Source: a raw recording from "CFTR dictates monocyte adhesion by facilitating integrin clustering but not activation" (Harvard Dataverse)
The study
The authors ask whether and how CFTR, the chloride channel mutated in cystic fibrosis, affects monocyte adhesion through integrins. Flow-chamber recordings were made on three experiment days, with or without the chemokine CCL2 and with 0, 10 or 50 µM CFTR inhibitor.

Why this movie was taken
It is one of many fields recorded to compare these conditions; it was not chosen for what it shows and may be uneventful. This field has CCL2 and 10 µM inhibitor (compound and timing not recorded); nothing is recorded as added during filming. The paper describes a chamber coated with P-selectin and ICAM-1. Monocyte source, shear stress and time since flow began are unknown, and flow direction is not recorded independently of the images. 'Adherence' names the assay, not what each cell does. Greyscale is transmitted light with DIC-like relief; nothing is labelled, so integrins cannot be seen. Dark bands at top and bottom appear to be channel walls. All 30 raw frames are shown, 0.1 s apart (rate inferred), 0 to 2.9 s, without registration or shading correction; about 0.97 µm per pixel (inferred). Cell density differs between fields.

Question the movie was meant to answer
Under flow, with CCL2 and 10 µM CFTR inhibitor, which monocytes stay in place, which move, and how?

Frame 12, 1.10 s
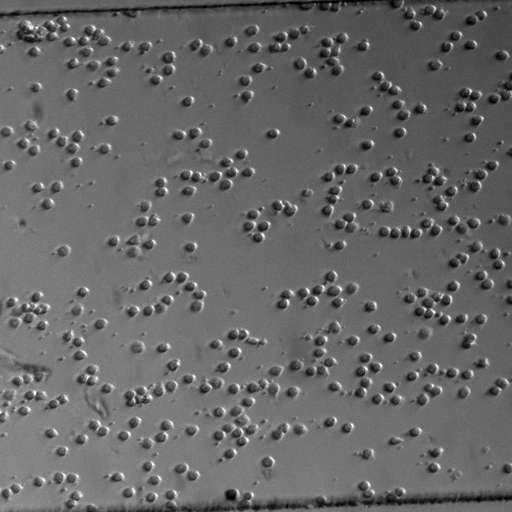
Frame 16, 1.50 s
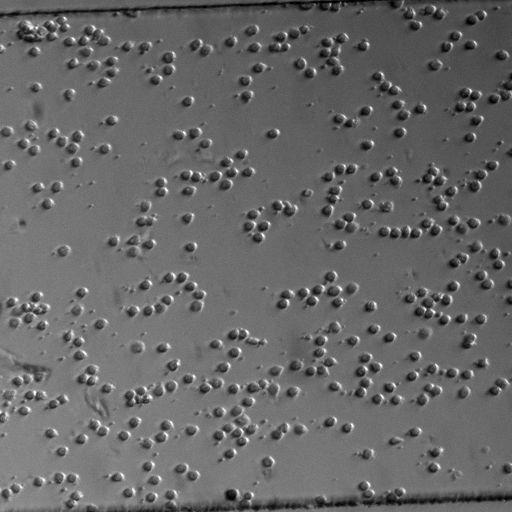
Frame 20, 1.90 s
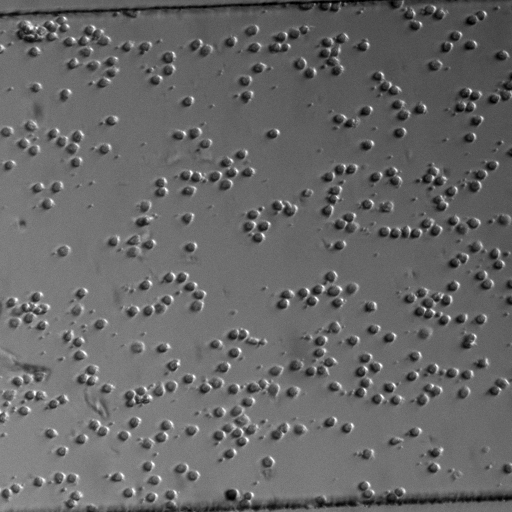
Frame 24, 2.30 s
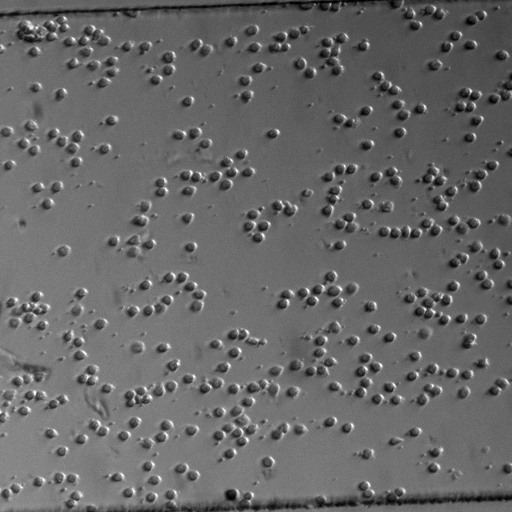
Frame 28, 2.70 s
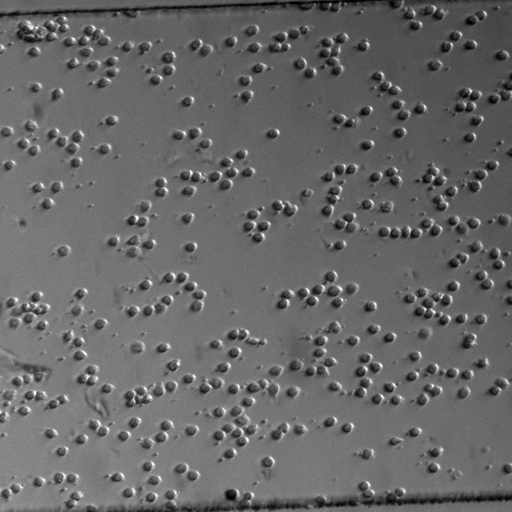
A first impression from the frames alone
A moving monocyte passes apparently over an anchored one and is not captured. Seen: the mover touches its neighbour near 1.1 s and overlaps it more and more from 1.5 s. At about 2.0-2.1 s the two merge into one compact, very high-contrast body. By 2.7 s two round cells are visible, and the leading one keeps going. A cell still occupies the original anchored position. Inference: the strong contrast at full overlap suggests two stacked cells bending light in series, so riding over fits better than squeezing past. Established: leukocytes can capture each other through L-selectin and PSGL-1, so prolonged contact without capture or dislodgement is a useful counterexample in a field full of chains. Passage is slow during contact and quick on the way off, as expected if the cell exchanges floor bonds for weak cell-cell contact.

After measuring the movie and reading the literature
A rolling monocyte climbs across an anchored one
In one film, a slowly rolling white blood cell meets an anchored one head on, slows, crosses it so that the two overlap almost completely in the image, and comes off downstream while the anchored cell stays where it was.

What could not be tested comes first: these films have no height information, no separate labels and no selectin blocking, so 'over' and any bond mechanism are inferences.

In this field almost every monocyte is still; three stand out as moving. One of the three meets an anchored neighbour head on, and it passes. It approaches at about 14 px/s, halves its speed on contact and overlaps its neighbour increasingly, until in frames 21-23 the centres lie within about 0.5 to 2.6 px, against a cell width of 11-12 px. Two bodies become one compact body of smaller area and stronger, partly saturated relief; then two round cells separate. All raw frames were used, without averaging or registration, and there is no drift or splice.

The cell left at the original spot is the original one: 0.997-0.998 correlation with itself and 0.0 px shift, against at best 0.94 for the mover and 0.971 for any other place in the image. Slipping by at floor level would need a sideways detour of about a cell width; 1-2 px was measured. A true going-around in another movie keeps the cells side by side. So stacking is strongly favoured, and a floor-bound cell that does not budge makes 'over' likelier than 'under'. Against this, the two-cell image model fits poorly at full overlap and gives the mover only 0.55-0.76 of its usual amplitude, so the picture is not a simple sum of two cells in series, as the reader's optical argument would have it.

The reader's mechanism is weaker still. The fastest phase is at full overlap (about 26 px/s); coming off, the cell is back near its approach speed. Climbing, then faster flow higher up, would explain this without bond exchange; a released tether could too. 'Not captured' is only partly shown, as the film ends with the cells one diameter apart. Nor is it a clear counterexample to secondary capture, which is described for bystander cells and already includes rolling on adherent leukocytes through L-selectin and PSGL-1, monocytes included.

Near-complete overlap was found in 0 of 5 other movies. One of 5, with CCL2 and 50 uM inhibitor, shows a mover partly overlapping two anchored cells, then nearly stopping among others; only the second anchored cell is firmly identified afterwards. One movie was not testable and three were sampled, not exhaustively searched. No rate or inhibitor effect follows.

The record says nothing of this; the paper could not be opened. The event is real and well resolved in time, but of a known kind.

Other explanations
1. Squeezing past at floor level: about 0.03. Needs a sideways shift near 11-12 px, or strong flattening; 1-2 px was measured. Going around, seen in other8 near (150,45), keeps the cells side by side.

2. Exchange, the newcomer sticking and the old cell leaving: about 0.02. Occupant before/after 0.998 and 0.0 px; best mover match 0.94.

3. Mover passing underneath: about 0.05. DIC does not exclude it directly; the upper cell should have shifted.

4. Mover already raised, no real contact: about 0.05. It approaches slowly and steadily and halves its speed at the neighbour. A small fixed fleck beside the contact may contribute to the slowing.

5. Adhesive versus purely mechanical cause of the speed changes: untested; cannot be separated.

6. Raw-data artefact: under 0.01. All 30 raw frames were used without averaging, registration or excerpting; no drift or splice. Two-dimensional projection does hide height, and that is why over/under stays inferred. Saturation in frame 22 affects the contrast figure, not the track.

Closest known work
Nearest opened: PMC6527602, review of L-selectin: L-selectin/PSGL-1 in trans supports secondary tethering and rolling of bystander leukocytes on already adherent leukocytes, including human monocytes. Same: one leukocyte moving in contact with an adherent one under flow. Left as new: only the time course of a single head-on pass by a cell already moving along the floor, with the anchored cell shown unmoved.

PMC2121073 (Alon et al. 1996; not opened, cited by that review): by title, leukocyte-adherent leukocyte interactions nucleate rolling in shear flow; detail not compared.

PMC3281875 (opened by keyword): disturbed flow around adherent cells, and cited models of colliding deformable cells; no pass-over in the passages read.

PMC13685610 (opened by keyword): actin cortex and integrin clustering, related to the source study; nothing on cell-cell passage in the passages read.

PMC4928115 (abstract only): rolling neutrophils jump forward when a tether breaks; an alternative source of the quick step.

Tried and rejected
Drift, splice and repeat checks found nothing. A centroid of difference energy is biased by overlap, so the template fit was preferred. The additive two-cell image model went against the reader's optical argument: R2 0.47-0.68 and amplitude 0.55-0.76 in frames 21-23; contrast is therefore supporting evidence at most. The two other main movers meet no cell head on. In other8 the first anchored cell's identity score (0.965) is too low to prove that it is the same cell. Searches for neutrophil string formation and rolling on adherent neutrophils did not return the papers sought; PMC2191703 was not available.

